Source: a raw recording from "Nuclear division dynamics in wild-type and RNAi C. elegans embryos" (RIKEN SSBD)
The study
A collection of 3D time-lapse DIC recordings of early C. elegans embryos, either wild type or with one gene silenced by RNAi, made to measure nuclear division dynamics.

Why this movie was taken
It is one of several wild-type (N2) recordings in the collection, with no gene silenced; no treatment during filming is mentioned. It was not selected for what it shows and may be uneventful. Imaging is label-free DIC: there is no fluorescent marker, and contrast and relief come from optical differences in the specimen, not true height. The six panels are six focal planes of the same embryo, 3.5 µm apart, in reading order (left to right, top row then bottom), so a nucleus can pass from one panel to the next. There are 180 frames, 40 s apart, from 0 to 119.3 min; time since fertilisation is not recorded. Scale is 0.158 µm per pixel. Anterior is not marked. Each frame was shrunk and divided by its median brightness, so overall brightness changes over time are not meaningful. Eighteen frames are missing and appear black; these are gaps in the copy, not events. Material between planes is not sampled.

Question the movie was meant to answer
When and where do nuclei divide in this wild-type embryo over the recorded period, and how are they positioned across the focal planes?

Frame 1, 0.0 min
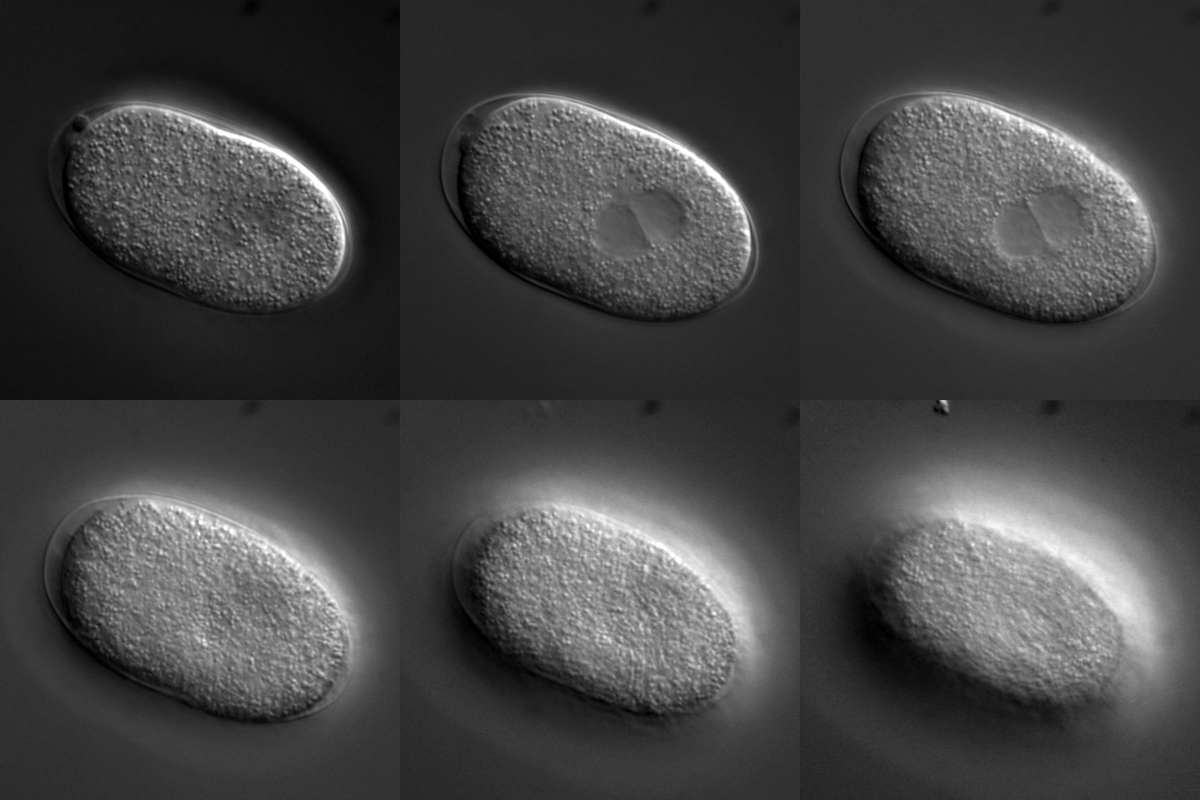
This is a one-cell C. elegans embryo, the zygote P0, inside its eggshell, shortly after its egg and sperm pronuclei have met. Yolk granules and other organelles make the cytoplasm coarse in DIC, while the pronuclei exclude them and stand out as smooth discs. Two such discs, each roughly 8 µm across, press together in the second and third planes, with a straight boundary between them, so their envelopes still appear intact and the cell is probably in late prophase.

The pair lies off-centre. A small round body at the opposite end, in the gap beneath the shell, is probably a polar body, which usually marks the anterior; the pronuclei would then have met in the posterior half, as is typical of wild type. From other work, the egg pronucleus travels along microtubules from the sperm-derived centrosomes, then the pair centres and rotates before the spindle forms. PAR polarity later pulls that spindle posteriorly, giving a larger AB and a smaller P1, whose descendants divide at different times.

The recording tests when and where these divisions occur without gene silencing. Nuclear disappearance and reappearance will report mitotic entry and exit, since chromosomes and PAR proteins are not labelled. No cleavage furrow divides the cell yet.

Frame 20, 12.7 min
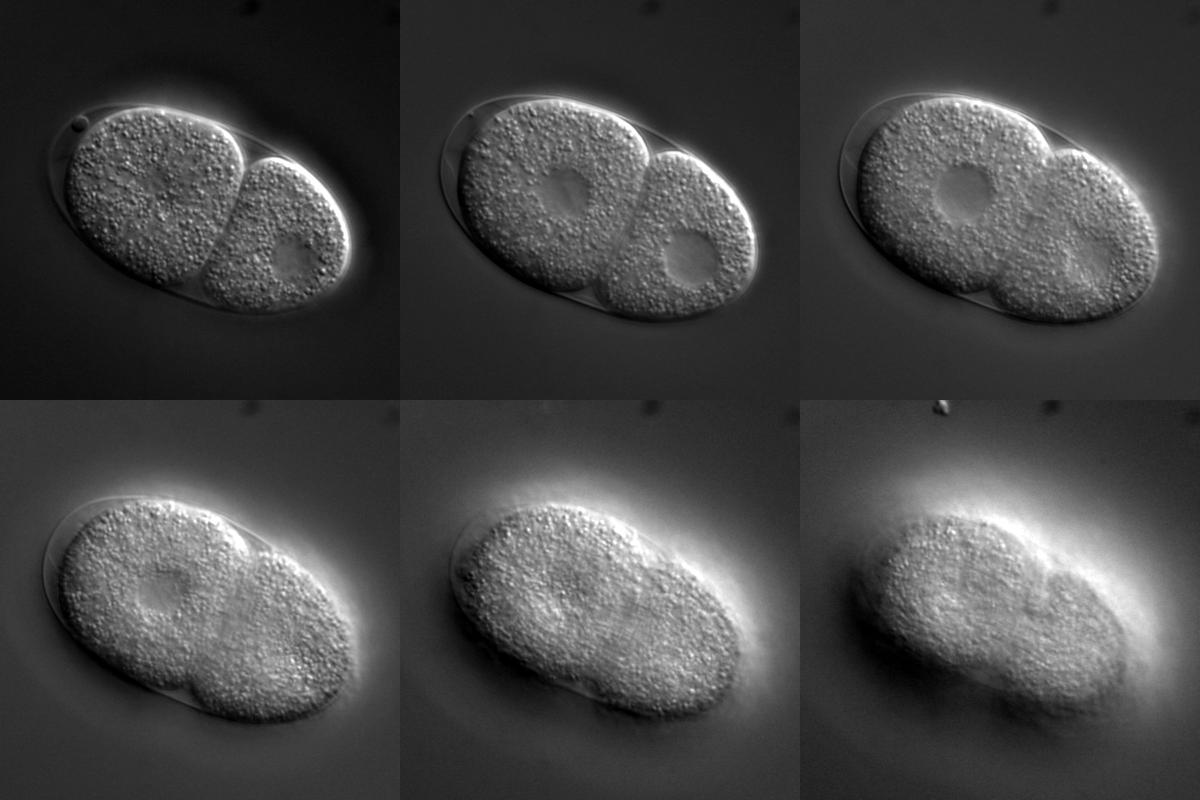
P0 has completed its first mitosis and divided unequally into AB and P1. The larger cell lies beside the polar body, which supports that end as anterior. By 2.0 min the pronuclei had moved toward the cell centre and their boundary had turned along the long axis, consistent with microtubule forces centring and rotating the centrosome pair. By 4.0 min their outlines had given way to an elongated, granule-poor spindle region on that axis, so the envelopes had largely broken down.

At 6.7 min a furrow was cutting in, deeper on one side; from other work, an actomyosin ring drives it where the spindle specifies. A complete boundary was visible by 8.7 min, and nuclei had re-formed in both cells by 10.7 min and then grown, probably by importing protein during S phase. Both cells are now in interphase and rounder, notched at their contact. AB's nucleus is near its centre, sharpest in the second and third planes; P1's lies posteriorly, in the first and second.

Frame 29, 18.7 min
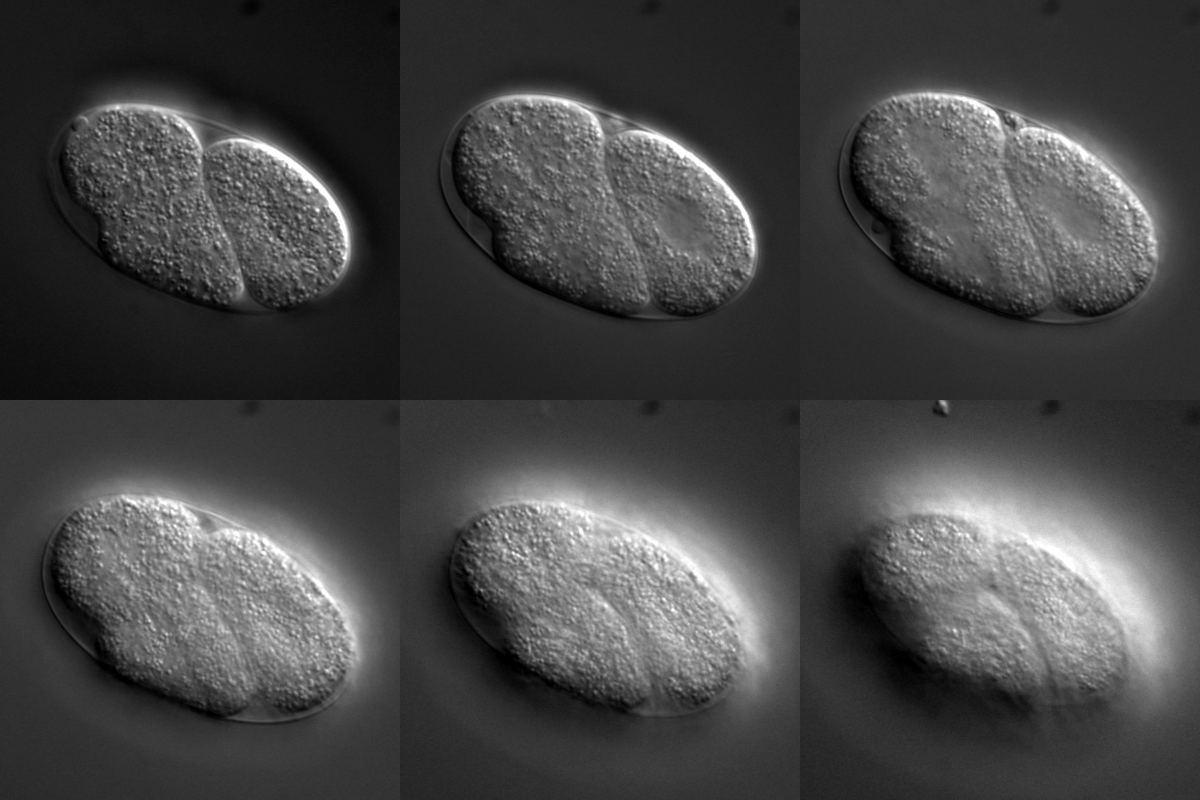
AB has entered mitosis ahead of P1 and is now in late mitosis, starting to cleave. Its nucleus was still a clear disc at 14.7 min, but by 16.7–17.3 min it had shrunk to a small, irregular granule-poor patch, indicating envelope breakdown. By 18.7 min AB has stretched obliquely, with granule-poor areas toward its two ends, probably the separating spindle poles and chromosomes. A notch on its anterior side and a curved cleft in the deepest planes show the furrow entering unevenly.

AB's spindle normally forms across the long axis; here the elongating cell probably skews as the shell confines it. One end pushes posteriorly alongside P1, tilting their boundary. That end would become ABp and mark the future dorsal side.

P1's nucleus has moved toward the cell centre and slightly deeper, to the second and third planes, and its edge is softening, suggesting late prophase or early breakdown. In other work, this lag reflects P1's slower replication and AB's richer supply of the mitotic activators PLK-1 and CDC-25.

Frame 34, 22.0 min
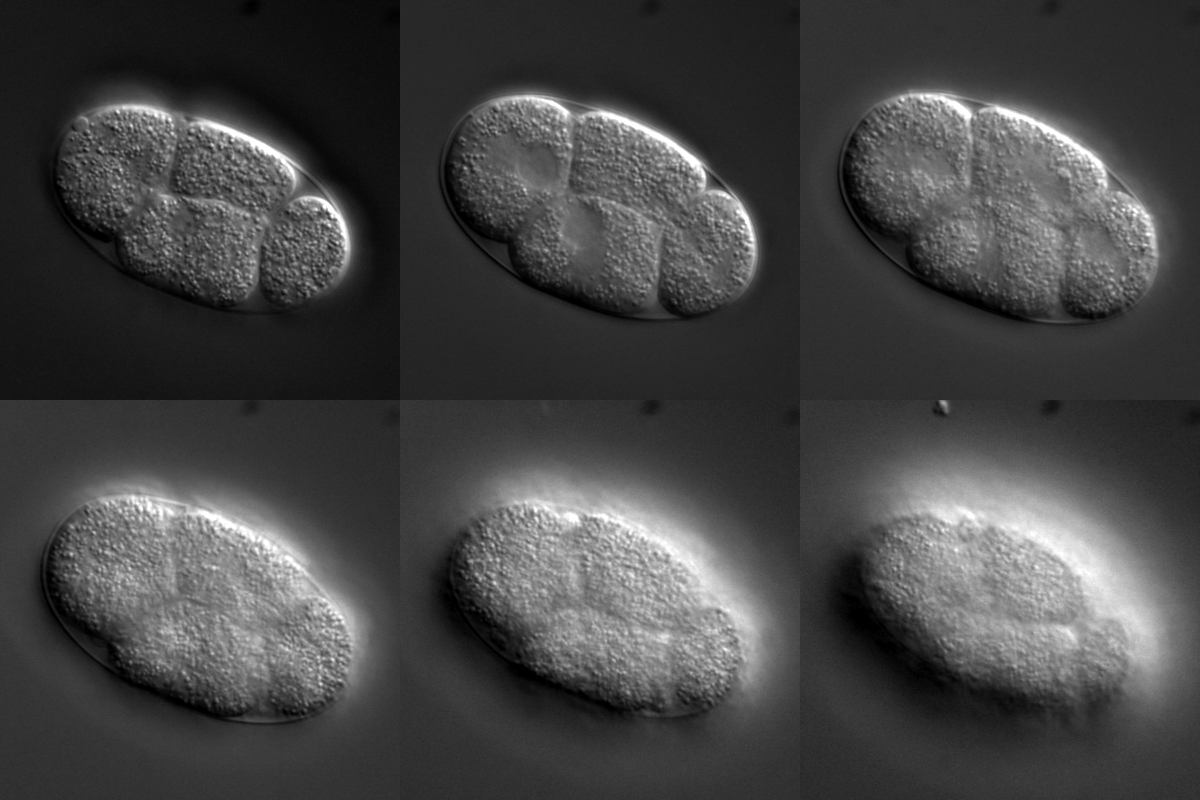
The embryo has reached the four-cell stage: AB finished dividing into ABa and ABp, and P1 followed about two minutes later. AB's furrow deepened from the anterior side at 19.3–20.0 min and joined the opposite boundary by 20.7 min. Over the same time P1's nuclear disc gave way to an elongated, granule-poor spindle region along the long axis, so its softened edge at 18.7 min was probably early envelope breakdown. P1's furrow began at 20.7 min and was deep by 21.3 min, leaving a larger EMS and a smaller P2 at the posterior pole.

Smooth nuclei have re-formed in ABa and ABp, clearest in the second plane. Paler patches in EMS and P2 in the third plane are probably nuclei still reassembling.

The four cells now form a diamond, with ABp marking dorsal and EMS ventral. P2 touches ABp and EMS but not ABa. In other work, P2 uses that contact to signal ABp through Notch, making it differ from ABa, and to polarise EMS through Wnt.

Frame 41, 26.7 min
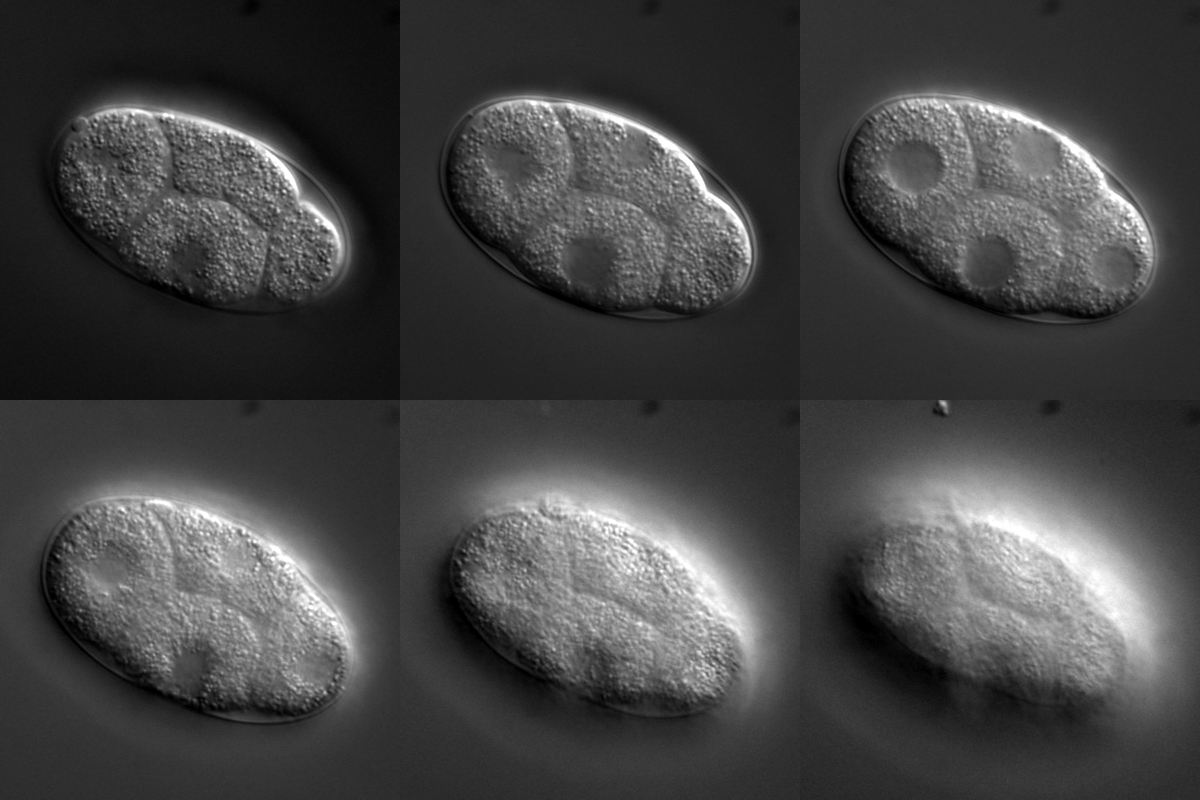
The embryo stays at four cells and is in interphase: nuclei rebuilt after the last divisions are growing, probably by importing protein as DNA replicates. ABa's nucleus enlarges steadily to a sharp disc about 8 µm wide, while P2's becomes distinct by 24 min but stays smaller, in keeping with its smaller cell. All four are visible together in the third plane, with ABp's spanning roughly the first four and EMS's paler and close to the ventral surface. All nuclei still exclude granules within clear outlines, so none shows envelope breakdown.

ABp's nucleus re-formed near the new boundary with ABa and has since moved about 4 µm toward the dorsal side, perhaps carried by its centrosomes.

The cells also settle together. ABa bulges into EMS, ABp domes against EMS, and the notch between EMS and P2 becomes shallower. Relaxing cortical tension after cytokinesis, together with cadherin adhesion, probably lets the contacts spread.

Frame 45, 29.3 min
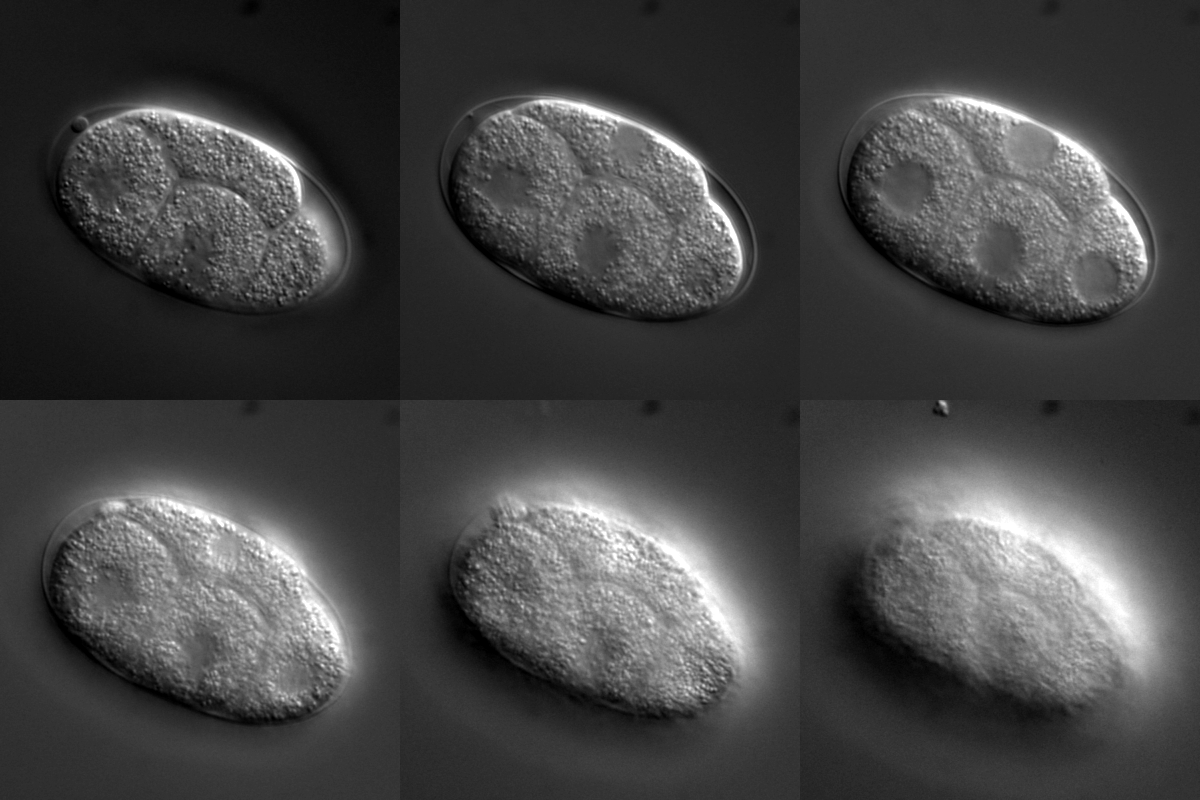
The embryo remains at four cells, but the cells are now shifting against one another inside the shell. ABa slides dorsally, its nucleus moving about 3 µm with it, while EMS's nucleus stays by the ventral surface, drifts slightly anteriorly and becomes clear in the second plane. The ventral end of the ABa–EMS boundary moves anteriorly in the deeper planes, carrying along a small attached body, possibly the second polar body. P2's nucleus shifts about 2 µm dorsally and slightly anteriorly as P2 draws away from the posterior shell, and a gap opens around the polar body at the anterior end.

The movement is gradual and involves all four cells, suggesting a partial roll or rearrangement driven by cortical tension and adhesion; these planes cannot separate the two.

ABp's nucleus reverses its dorsal drift and returns about 2 µm toward the cell centre, probably through centrosome pulling. It looks narrower and less regular, and ABa's edge is softer too, so both AB daughters are probably in prophase. All four nuclei still exclude granules, so envelope breakdown is not evident.

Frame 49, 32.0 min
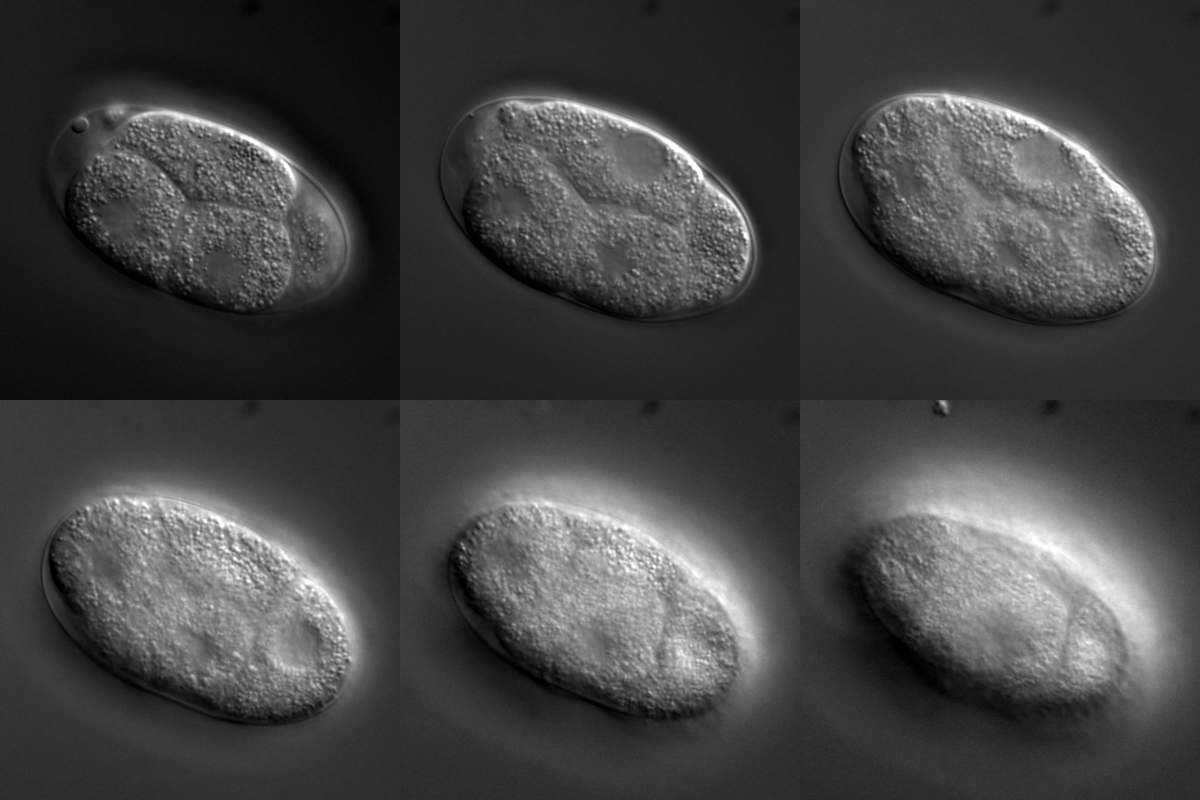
ABa and ABp are now in mitosis together. By 30.7 min both nuclei had shrunk to small, irregular granule-poor patches, indicating envelope breakdown, whereas EMS and P2 keep clear nuclei. In other work, AB daughters likewise divide nearly synchronously and before EMS and P2.

ABa has pale patches in the first two and the fourth and fifth planes, perhaps opposite ends of a spindle running obliquely through the depth. No completed cleavage is evident.

From 30.7 min the cells also turn quickly within the shell. P2's nucleus sinks from the third to the fourth plane, while the small attached body rises from the fourth and fifth to the first and second; the polar body under the shell stays put. Elongating AB cells, confined by the shell, probably drive this.

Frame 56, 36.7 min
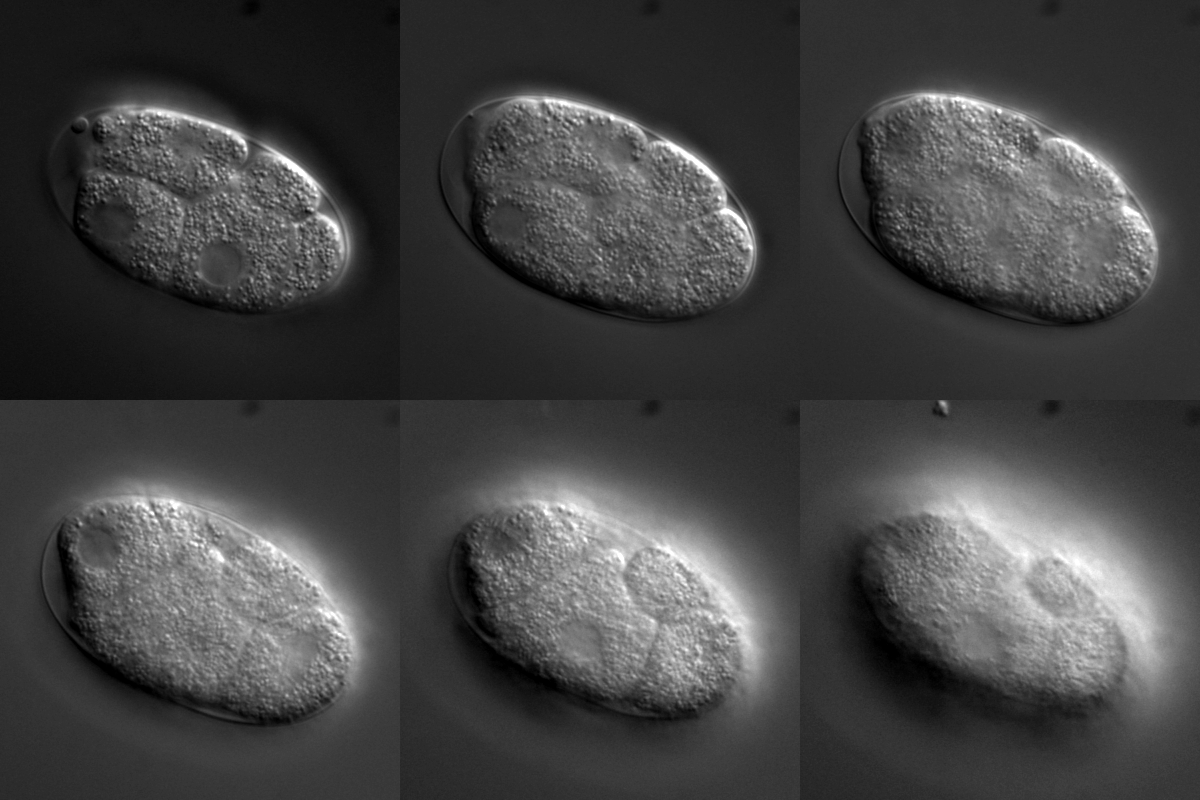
The embryo has reached seven cells: ABa and ABp finished dividing almost together, EMS followed, and P2 remains undivided. By 32.7–33.3 min, new clefts in the deeper planes and nuclei re-forming at two depths show that each AB cell split mainly through the imaging depth. Those nuclei are now clear discs, one pair sharpest in the first plane and the other in the fourth to sixth. Both deep daughters lie farther anterior than their sisters. In other work, chiral actomyosin flows skew these two divisions (PMC7394549) and put the left daughters anterior, so the deep pair is probably ABal and ABpl, and the pair near the first plane ABar and ABpr.

EMS's large nucleus gave way by 34.7 min to an indistinct granule-poor region. A shallow notch at 35.3 min is now a deep cleft, separating anterior MS from posterior E, which adjoins P2; their nuclei are not yet distinct. Wnt from P2 normally orients this spindle and specifies E as gut. P2 still has a pale nuclear area in the third and fourth planes.

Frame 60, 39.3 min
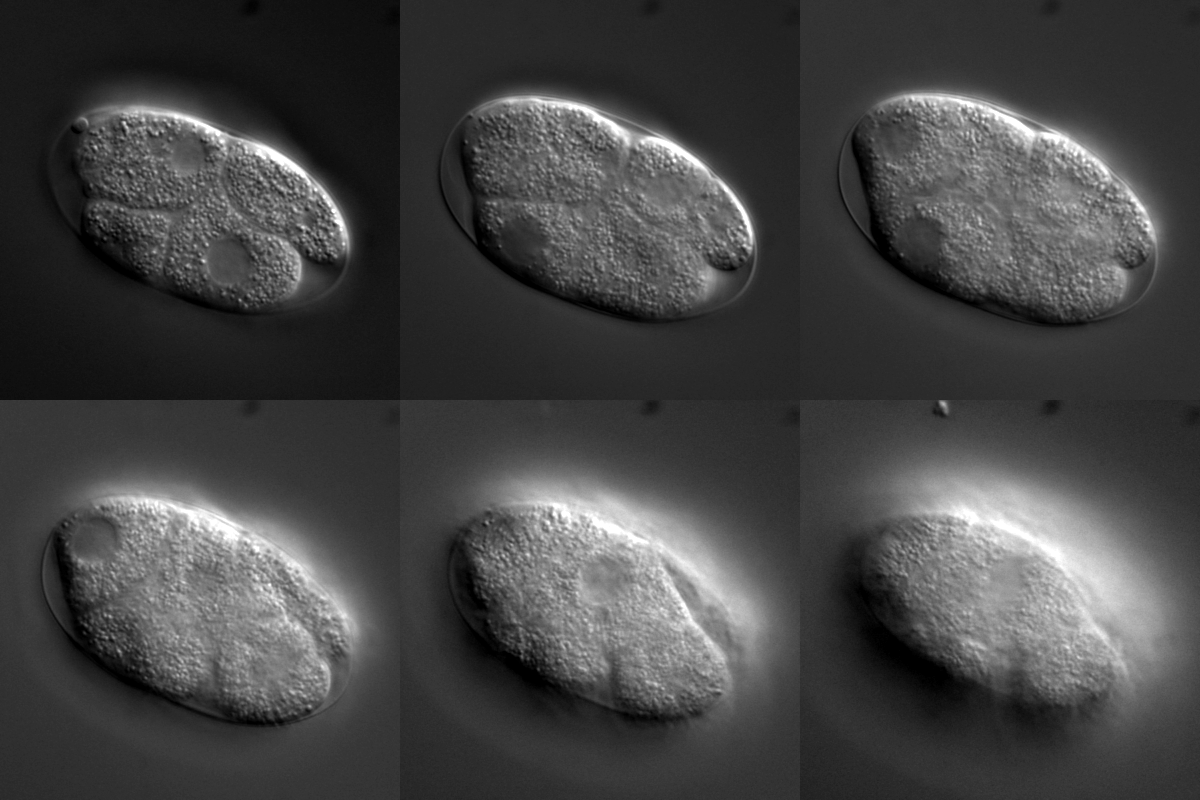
The seven-cell embryo is rolling about its long axis inside the fixed shell. ABpl's deep nucleus moves only about 2 µm until 38.0 min, then travels about 8 µm toward the former ventral side by 39.3 min. ABal's nucleus rises toward the third and fourth planes, ABar's sinks from the first to the second and third, and the rounded E cell leaves the deepest planes. These linked movements in opposite directions fit a roll better than one migrating cell. In other work, chiral cortical flows and cell-shape changes drive such reorientation; the shell probably guides it here.

MS has rebuilt its nucleus, now a disc in the first plane, and E's is probably the softer patch in the second and third, so both are entering interphase.

P2's nuclear area in the fourth plane looks more diffuse, perhaps marking mitotic entry. From 38.0 min a space opens at the posterior pole, and by 39.3 min a cleft separates a small granular lobe beside E from the cells below. This could be P2's furrow or a contact opened by the roll, so a division is not yet established.

